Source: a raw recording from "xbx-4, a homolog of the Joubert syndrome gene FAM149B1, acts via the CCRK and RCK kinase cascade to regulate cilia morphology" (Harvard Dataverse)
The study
The authors study XBX-4, the worm homolog of the Joubert syndrome protein FAM149B1, in sensory cilia. The deposit holds GFP time-lapses of AWA, amphid (head) and phasmid (tail) cilia in wild type and dyf-18 mutants (DYF-18 is the worm CCRK kinase), with kymographs and particle velocities.

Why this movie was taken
It is one of several recordings made to look for XBX-4 particle movement in cilia and compare genotypes. All were deposited, including those filed as not moving or discarded; which group this one belongs to is not stated. It shows the tail of a live dyf-18 mutant at the phasmid cilia. Grey is XBX-4::GFP, expressed from the xbx-4 promoter (promoter and tag order inferred from the file name). Dendrites and tissue autofluorescence may also appear. Single plane, one channel, 341 frames 0.301 s apart (0 to 102.3 s), 0.133 µm per pixel, about 68 µm across. No stimulus is recorded. Lightly smoothed, gamma 0.5, no bleach correction; the brightest spots may clip. Black edges in the last frame suggest earlier motion alignment, so border shifts or whole-image jumps may be artefacts.

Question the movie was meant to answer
Where is XBX-4::GFP in dyf-18 mutant phasmid cilia, and does any of it move along them?

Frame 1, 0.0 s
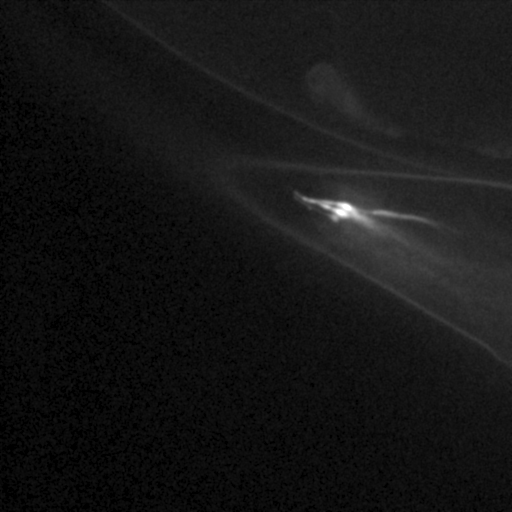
The phasmids are paired chemosensory organs in the worm's tail. On each side, the PHA and PHB neurons send dendrites backward, each ending in a cilium housed in a glial channel. In C. elegans cilia generally, intraflagellar transport (IFT) trains leave the base on kinesin-II and OSM-3 and return on dynein, at roughly 0.5 to 1.3 µm/s. Other work links the CCRK-family kinase DYF-18 to cilium structure and motor regulation. The experiment asks whether XBX-4 still enters cilia without this kinase, and whether any of it travels like IFT cargo.

At the start, XBX-4::GFP is concentrated in two adjacent swellings, probably the ciliary bases or dendrite endings of PHA and PHB. Fainter signal continues about 6 to 7 µm toward the tapering tail tip along two closely packed processes, most likely the cilia, so in this mutant XBX-4 is probably not excluded from the shaft. The protein is also present in the blurred dendrites running forward. A dimmer spot beside the bases and a separate thin process farther forward cannot be identified here; they may belong to another neuron or the opposite phasmid.

The shaft signal is uneven, but one frame cannot separate moving particles from fixed deposits or overlapping cilia, and clipping at the bases hides internal detail.

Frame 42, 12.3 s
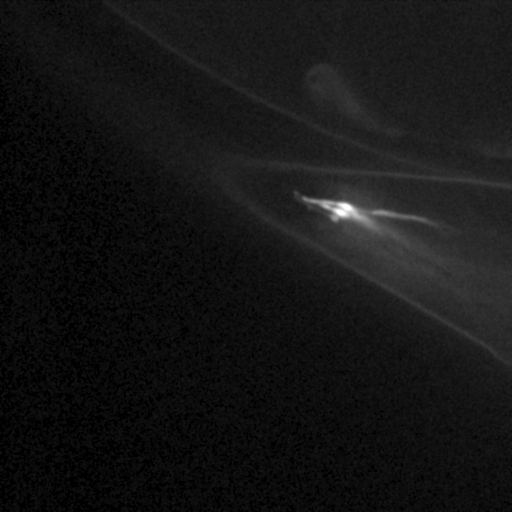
XBX-4::GFP keeps its overall distribution over these 12 s, with both presumed ciliary bases strongly loaded and the fainter pool still reaching the far end of the shafts, but part of the shaft pool is moving outward. The persistent base signal suggests a retained or steadily replenished pool, though clipping would hide modest exchange.

From about 4 to 9 s, a faint enrichment travels from roughly 3 to 5.5 µm along the closely packed distal shafts, at about 0.4 µm/s. From about 5 s, a broader one creeps out along the cilium without the bead and sits near 3 µm at 12.3 s, which is why that shaft now looks brighter at this level. Both stand only about 10% above the steady shaft signal, so single views hardly reveal them. The bead on the other cilium stays in place, weaker than at the start, so it looks like an anchored deposit or a fixed overlap of the two cilia.

Directed outward motion fits carriage by a kinesin-driven train, although the pace is below the usual IFT range. No comparable movement back to the base is evident.

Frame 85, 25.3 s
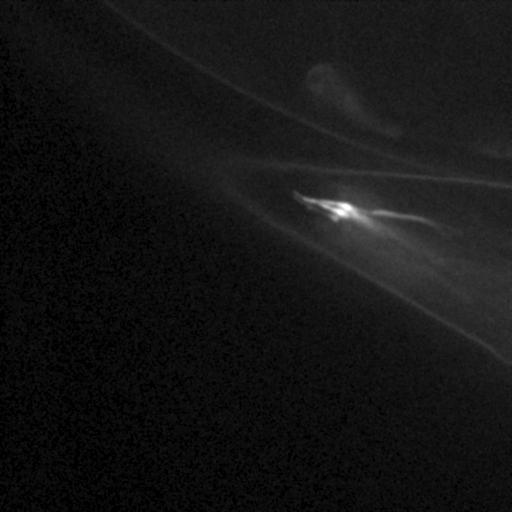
XBX-4 remains strongly enriched at the two presumed ciliary bases and present along both shafts, with no net loading or emptying over these 13 s, while another portion moves outward through the cilia. Between about 18 and 23.5 s, a faint enrichment runs along the distal shafts from roughly 3.3 to 5.2 µm, at nearly 0.4 µm/s, and is lost before the tip. The two cilia lie too close together there to say which one carries it. A steady overall pool with particles leaving the base fits exchange in which entry and exit balance, although the returning half is not seen.

The short bead on one cilium persists near its base while signal moves past it, which favours a slow or anchored XBX-4 deposit, or a fixed overlap, over a single passing train. The tip reaches only a fraction of a micrometre farther, more likely a tilt or focus change than growth.

The dim spot beside the bases tapers into a faint thread running roughly parallel to the shafts. It may be the base of another, out-of-focus cilium, possibly from the opposite phasmid, though its identity remains uncertain.

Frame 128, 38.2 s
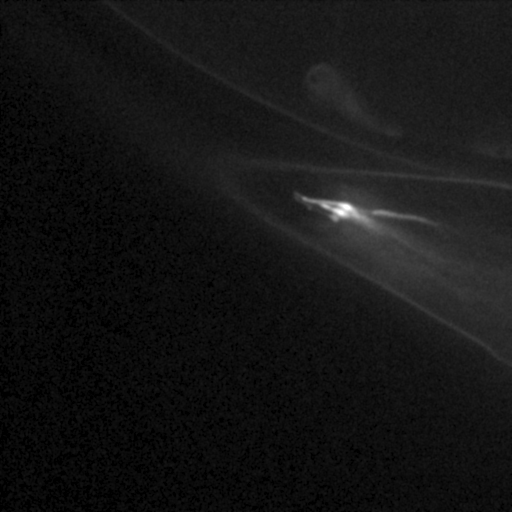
XBX-4 continues to move outward through these dyf-18 mutant cilia, while both presumed bases stay heavily loaded and the shafts stay labelled to their far end. On one cilium, an enrichment creeps from about 2.8 µm at 30 s to 3.6 µm at 38 s, near 0.1 µm/s. On its neighbour, another advances from about 1.7 µm at 33 s to roughly 2.6 µm at 38 s, near 0.2 µm/s. A third, faster one crosses part of the distal shafts at about 31 to 35 s. These speeds lie below the usual IFT range, most clearly near the base.

The bead about 2 µm along one cilium looks sharper and brighter because the advancing enrichment is crossing its position. The bead itself has held that place throughout, so an anchored or slowly exchanging deposit, or a fixed overlap, still underlies it.

DYF-18 acts upstream of the kinase DYF-5 (PMC9391949), and loss of DYF-5 has been reported to slow kinesin-2 motors, so slow carriage is plausible here. This movie does not label a motor, so the carrier is inferred.

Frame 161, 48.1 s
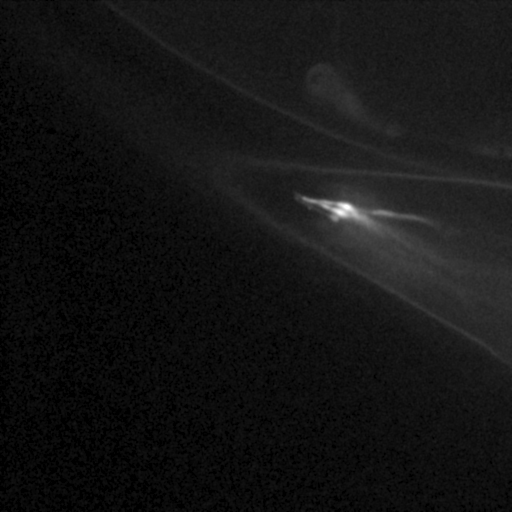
XBX-4 is still moving outward in these mutant cilia, and this explains why the shaft pattern has partly reversed. Since about 38 s, an enrichment has advanced along one cilium from roughly 1.7 to 3.0 µm, near 0.13 µm/s, giving the broad brightening now seen there. On the neighbour, the particle that was crossing the bead at 38.2 s has moved on into the distal shafts, reaching about 5 µm by 46 s, so the bead it leaves behind is dimmer.

The bead does not travel with it, which separates a stationary deposit or overlap from a mobile fraction passing over it. The enrichment seen at this same level at 12.3 s was likewise a particle on its way out.

Both presumed bases stay strongly loaded and the tip stays in place. Over these 10 s the bases dim only slightly, in line with the gradual fading of dendrites and tissue, probably photobleaching with some focus loss. Outward delivery is therefore visible without net filling of the cilium.

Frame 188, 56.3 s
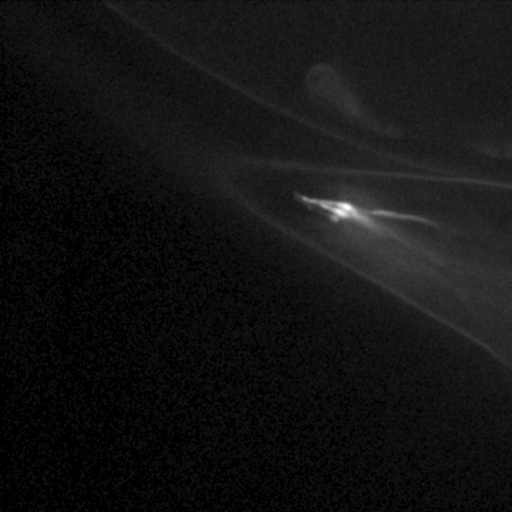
XBX-4 reaches the distal end of the cilia during these 8 s. Signal in the last micrometre of the shafts rises by roughly 15% above its level at about 43 s, peaks near 51 to 54 s and begins to ease, just after the particle last followed near 5 µm at 46 s would have arrived. This fits delivery to the tip, where IFT trains in other C. elegans cilia are dismantled and remodelled (PMC9300729), although a slight tilt could add to it.

The broad enrichment on one cilium moves from about 3.0 to 3.4 µm by 51 s and then loses contrast, so its disappearance from the earlier level is at least partly departure outward. On the neighbour, a new enrichment leaves the base region near 50 s, passes the bead's position around 52 s and lies near 2.8 µm by 55 s. The bead brightens as it passes and dims afterward, while staying in place.

Both bases remain heavily loaded. No clear enrichment returns toward them, so how XBX-4 leaves the tip is not shown.

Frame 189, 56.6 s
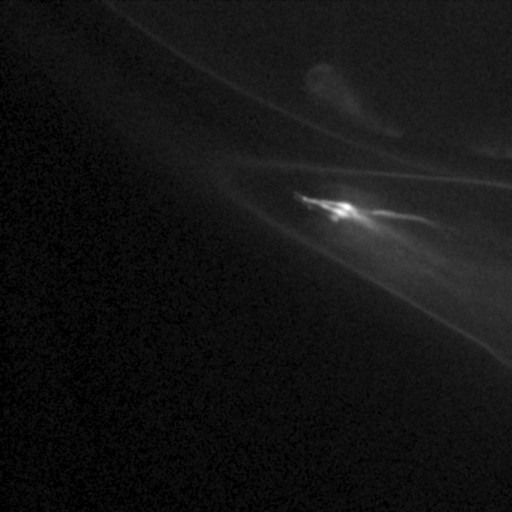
XBX-4 does not visibly redistribute in these mutant cilia over this single 0.3 s step. Both presumed ciliary bases stay loaded, the bead on one cilium stays in place, and its neighbour's shaft remains smooth. The enrichments followed so far move at roughly 0.1 to 0.4 µm/s, so one would advance only about 0.03 to 0.12 µm here, well below the optical blur. This pair of frames can neither reveal nor exclude transport.

The tip still holds slightly more XBX-4 than it did before 46 s, which fits the recent arrival. The faint thread and the dendrite edges look different mainly because the whole image, including the empty area outside the worm, was briefly darker in the preceding frame, so their change does not report XBX-4 movement.

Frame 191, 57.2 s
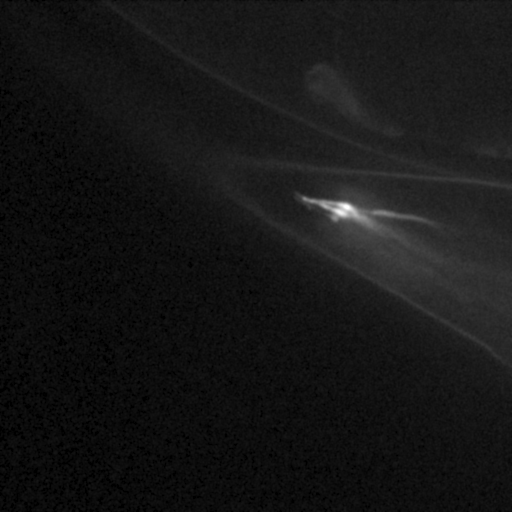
XBX-4 stays concentrated at both presumed ciliary bases and present to the far end of the shafts, so the dyf-18 mutant cilia show no net loading or emptying over these 0.6 s. The bead about 2 µm along one cilium looks flatter, but XBX-4 is not leaving it in this step: its signal is unchanged, and the image has a brief rise in background, even outside the worm, that lowers the contrast of faint structures. The dim spot, the dendrites and the tip soften for the same reason.

The bead's real dimming came earlier, between about 52 and 55 s, as the passing enrichment moved on. That enrichment now lies near 3 µm, and at its recent pace it would move only about 0.1 µm in 0.6 s. The slow outward stream therefore probably continues unseen at this interval, while the bead itself remains an anchored deposit or a fixed overlap.

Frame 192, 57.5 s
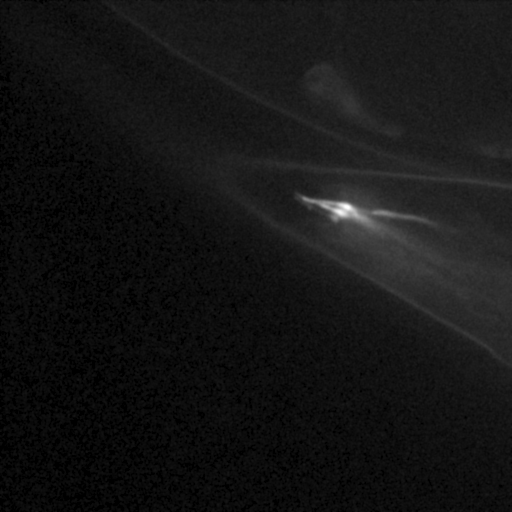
XBX-4 does not visibly redistribute in these dyf-18 mutant cilia over this single 0.3 s step. Both presumed ciliary bases stay loaded, the weaker pool still reaches the far end of the shafts, and the dim spot beside the bases stays in place. The bead about 2 µm along one cilium holds the same signal as a moment earlier, although it is lower than when an enrichment passed it around 52 s.

The distal shaft looks slightly more even as the brief background rise ends, which does not indicate transport. Stability on this timescale is expected even with XBX-4 moving, because the enrichments followed so far advance no more than about 0.1 µm in 0.3 s and stand only about 10% above the continuous shaft signal.

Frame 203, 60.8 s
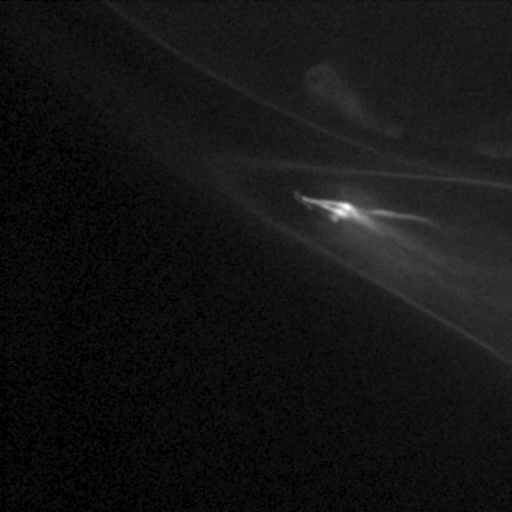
XBX-4 keeps its base-heavy distribution in these dyf-18 mutant cilia over 3.3 s, while the mobile fraction continues outward. The enrichment that passed the bead earlier advances from about 3.0 to 3.5 µm along its cilium, near 0.15 µm/s. On the neighbour, fresh XBX-4 gathers about 1.7 µm out from the base at roughly 59 to 61 s, as earlier enrichments did before setting off. Such slow steps are far shorter than the 1.6 to 4.3 µm a train at usual IFT speed would cover, so they are easy to miss between two views.

The bead about 2 µm along its cilium is only marginally weaker and has not moved. With the particle now beyond it, what remains is probably the anchored or slowly exchanging part, or a fixed overlap of the cilia. The sharper outline of other structures may reflect a slight focus change, but it does not explain an enrichment that shifts steadily along the shaft.

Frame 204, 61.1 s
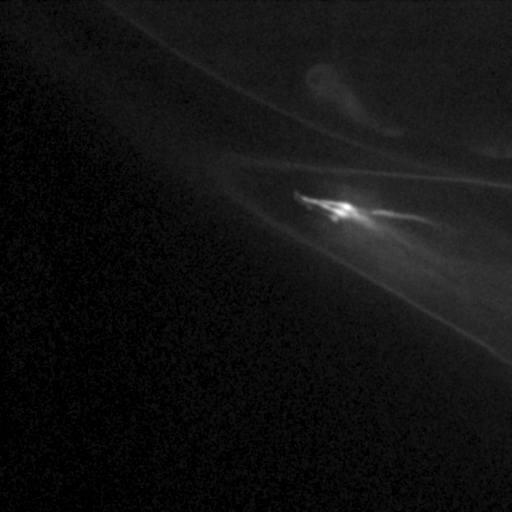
XBX-4 does not visibly redistribute in these dyf-18 mutant cilia over this single 0.3 s step. Both presumed ciliary bases stay loaded, and the weaker pool remains continuous to the far end of the shafts. A slight unevenness shows about 2 to 2.5 µm along one cilium, near the bead's position, but it does not exceed ordinary frame-to-frame variation.

The whole image is briefly darker, including outside the worm, which makes the faint thread harder to see and the dendrites look better defined without any XBX-4 having moved. The slow outward enrichments would advance only about 0.03 to 0.12 µm in this time, so their continued movement could not be seen here.

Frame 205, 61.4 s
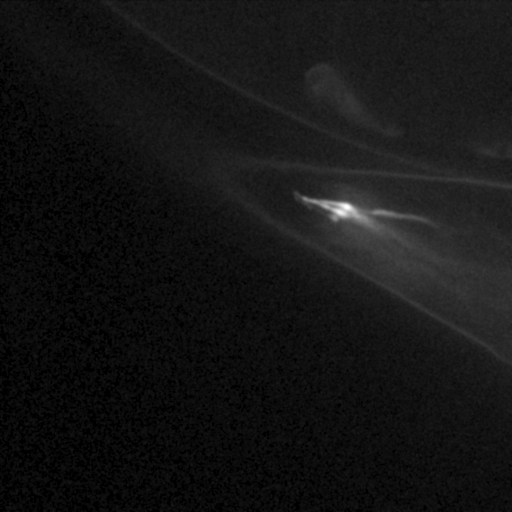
XBX-4 does not visibly redistribute in these dyf-18 mutant cilia over this 0.3 s step. Both presumed ciliary bases stay loaded, and the weaker pool still runs to the far end of the shafts. The slight unevenness about 2 to 2.5 µm along one cilium softens again, as expected of noise, and the bead's signal is unchanged.

The separate forward process and the dim spot look more diffuse because the background has returned to its usual level after the darker preceding frame, so nothing here reports XBX-4 movement. At the slow pace of the enrichments already followed, a step this short lies within the blur of the continuous shaft signal.

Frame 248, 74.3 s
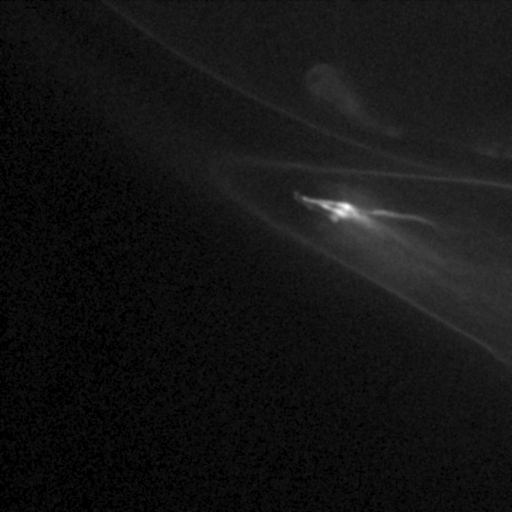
XBX-4 has moved outward along both cilia during these 13 s, and one of the moving enrichments accounts for the brightened bead. On the bead's cilium, signal emerges about 1.7 µm from the base near 69 s and reaches roughly 2.4 µm by 74.3 s, near 0.15 µm/s, so the distinct enrichment now at 2.5 µm is XBX-4 arriving at the bead's position from the base side. On the neighbour, the XBX-4 that had gathered near 1.7 µm at 60 s travels to almost 3.9 µm at about the same speed. An earlier enrichment crossed the distal shafts between about 60 and 64 s.

The two cilia brighten at different places and times, and each enrichment shifts steadily outward, which a tilt or focus change would not produce. The fixed bead beneath still fits an anchored deposit or overlap.

Both bases have dimmed, with their lowest level near 69 s and a slight recovery since. Bleaching and focus probably explain most of this, and loss of XBX-4 from the bases cannot be inferred.

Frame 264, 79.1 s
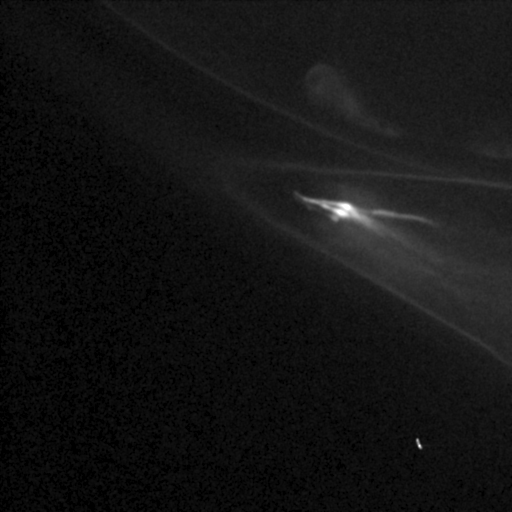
XBX-4 is seen leaving the bead's position outward in this dyf-18 mutant: the enrichment near 2.5 µm at 74.3 s reaches about 3.1 µm by 77.4 s and roughly 3.7 µm by 79 s, gaining speed as it enters the distal shafts. The fixed bead remains behind it, slightly softer. Anterograde trains in normal C. elegans cilia also speed up along the shaft (PMC9300729), although at two or more times this pace.

Both presumed ciliary bases brighten by about a quarter within roughly 0.6 s, near 78 s, after having changed little over the preceding seconds. The dendrite leading into them and the separate forward process brighten in the same step, while the shafts and tip do not. A sudden small shift of the tail or focal plane, bringing the bases and dendrites into better focus, explains this far better than a delivery of XBX-4 from the dendrites. The steady advance of the shaft enrichment began before that jump and continues after it, so focus does not explain its motion.

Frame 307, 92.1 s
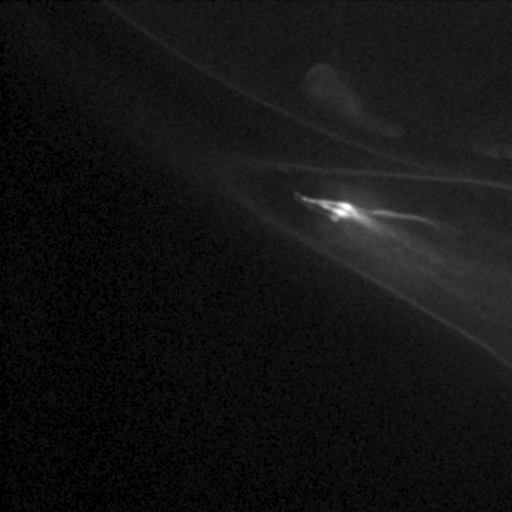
XBX-4 makes its clearest run along these dyf-18 mutant cilia in the first seconds of this interval. A discrete enrichment, up to about 30% brighter than the local shaft, travels from roughly 3.7 µm to 5 µm between 79 and 82.5 s at about 0.35 µm/s, two to three times faster than it moved nearer the base. Tip signal rises modestly over the next few seconds, which fits its arrival there.

A further enrichment then advances along one cilium from about 2.3 µm at 86 s to 3.5 µm at 92 s, near 0.16 µm/s, and forms the broad brightening now seen about 3 µm out. The similar brightenings at 12.3 and 48.1 s were also moving outward, so this level is a place particles pass through slowly rather than a fixed deposit. The neighbour's bead, dimmer and drawn out, has stayed in place.

Both bases remain heavily loaded and the shafts stay labelled to their far end. Repeated outward trips without net filling imply that XBX-4 also leaves, is bleached, or disperses, but no return movement is clear.

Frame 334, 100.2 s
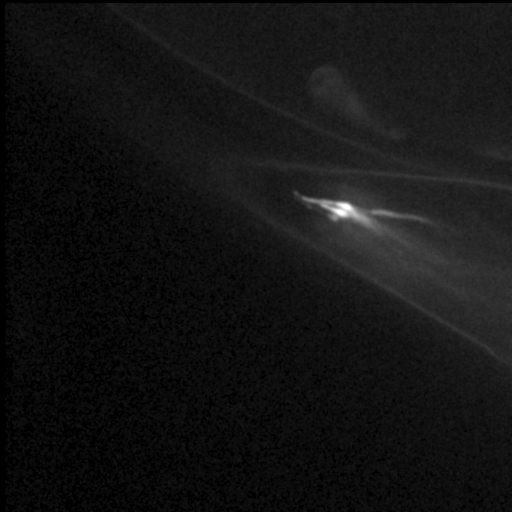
XBX-4 stays loaded at both presumed ciliary bases and present to the far end of the shafts, so the dyf-18 mutant cilia neither fill nor empty over these 8 s. The broad enrichment on one cilium continues outward, reaching about 3.8 µm by 94 s, and then can no longer be separated from the shared distal signal. This explains why the shaft about 3 µm out is thinner now. The neighbour's bead has merged into a smoother taper from the base.

The tail itself shifts or tilts at about 99.6 to 99.9 s. The autofluorescent body moves roughly half a micrometre relative to the cilia, the dendrites can be followed farther forward, and the dim spot beside the bases looks more irregular, while alignment leaves the new black border. Focus therefore probably accounts for the latest change in the bead and shafts, but not for the slow outward travel completed several seconds before it.

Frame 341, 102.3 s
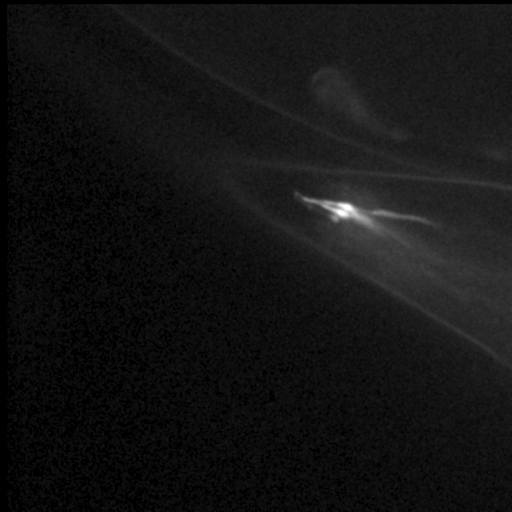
XBX-4 does not visibly redistribute in the dyf-18 mutant cilia over these last 2.1 s. Both presumed ciliary bases stay loaded and the weaker pool still reaches the far end of the shafts. The tail keeps drifting, with the autofluorescent body now about 0.8 µm from its earlier place relative to the cilia, so the blended bead and fainter dendrites probably reflect tilt, and slow particle motion cannot be judged here.

Over the whole recording, XBX-4 is concentrated at the presumed bases and probably present throughout the shafts, so losing DYF-18 does not exclude it from cilia. Part of it repeatedly travels outward, at mostly 0.1 to 0.2 µm/s over the first 3 µm and up to about 0.4 µm/s farther out, past a stationary bead. Directed movement toward the tip is therefore shown, and it resembles slow anterograde IFT, although the motor is not identified. No return movement is clear. Whether the slow pace comes from losing DYF-18 needs matched wild-type recordings.

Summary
PHA and PHB sense chemicals through cilia at their dendrite endings in the tail. In C. elegans generally, IFT motors carry cargo between ciliary base and tip; this movie asks whether XBX-4 behaves like such cargo without the kinase DYF-18. From 0 to 102.3 s, XBX-4::GFP stays concentrated in two adjacent swellings, presumably the ciliary bases. A weaker pool runs about 6 to 7 µm to the tip, and blurred dendrites contain some too. Within this steady pool, faint enrichments set off about 1.5 to 2 µm from the bases and move outward again and again on both cilia, at mostly 0.1 to 0.2 µm/s over the first 3 µm and up to 0.4 µm/s farther out. The brightenings about 3 µm along one cilium at 12.3, 48.1 and 92.1 s are such enrichments passing. A bead about 2 to 2.5 µm along the other stays in place and brightens as particles cross it, near 38, 52 and 74 s. The bases fade gradually until about 69 s, then jump by about a quarter near 78 s together with the dendrite, which points to a focus shift. The tail shifts again at about 99.6 s.

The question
The movie answers both parts. XBX-4 is strongest at the presumed bases, weaker along the shafts to the far end, and present in dendrites, so losing DYF-18 does not exclude it from cilia, assuming these processes are the phasmid cilia. Some of it also moves: at least eight outward trips can be followed, the clearest from about 1.7 µm at 69 s to 5 µm at 82.5 s. The separate forward process shows no such motion, which argues against drift. No return movement is clear, and faint or fast particles could be missed. Wild type is less certain: of two recordings from the same deposit, one shows a few outward streaks at roughly 0.3 to 0.5 µm/s and the other none, while a second dyf-18 recording shows outward streaks near 0.2 µm/s. This hints at slower movement in the mutant, but the sample is too small to claim it.

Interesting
First, the outward pace is well below normal phasmid IFT, which starts near 0.5 µm/s and rises above 1 µm/s (PMC9300729), yet it too quickens along the shaft. DYF-18 acts upstream of DYF-5 (PMC9391949), whose loss has been reported to slow kinesin-2 motors, so slow trains are one explanation; brief, repeated attachment to faster trains is another. Confidence in the slow outward motion is high, in its cause low. Imaging XBX-4 together with OSM-3 or an IFT-B protein, in mutant and wild type, would test it.

Second, XBX-4 probably accumulates briefly at the tip: distal signal rises by about 15% at 51 to 54 s, after a particle approached at 46 s, and then falls. Delivery, remodelling and return would explain this, but a tilt could contribute. Confidence is moderate. Photobleaching the tip and watching its recovery would separate these.

Third, the bead may be an XBX-4 retention site or merely a bend or overlap, and the two shafts converge into what looks like one process over the last 2 to 3 µm. Both cilia may be packed in their shared channel; loss of DYF-18 lengthens cilia elsewhere (PMC9391949), so one being short is less likely. A separate process beginning about 3 to 4 µm forward of the bases could be PQR or the opposite phasmid. Separate PHA, PHB and PQR markers in focal stacks would tell.

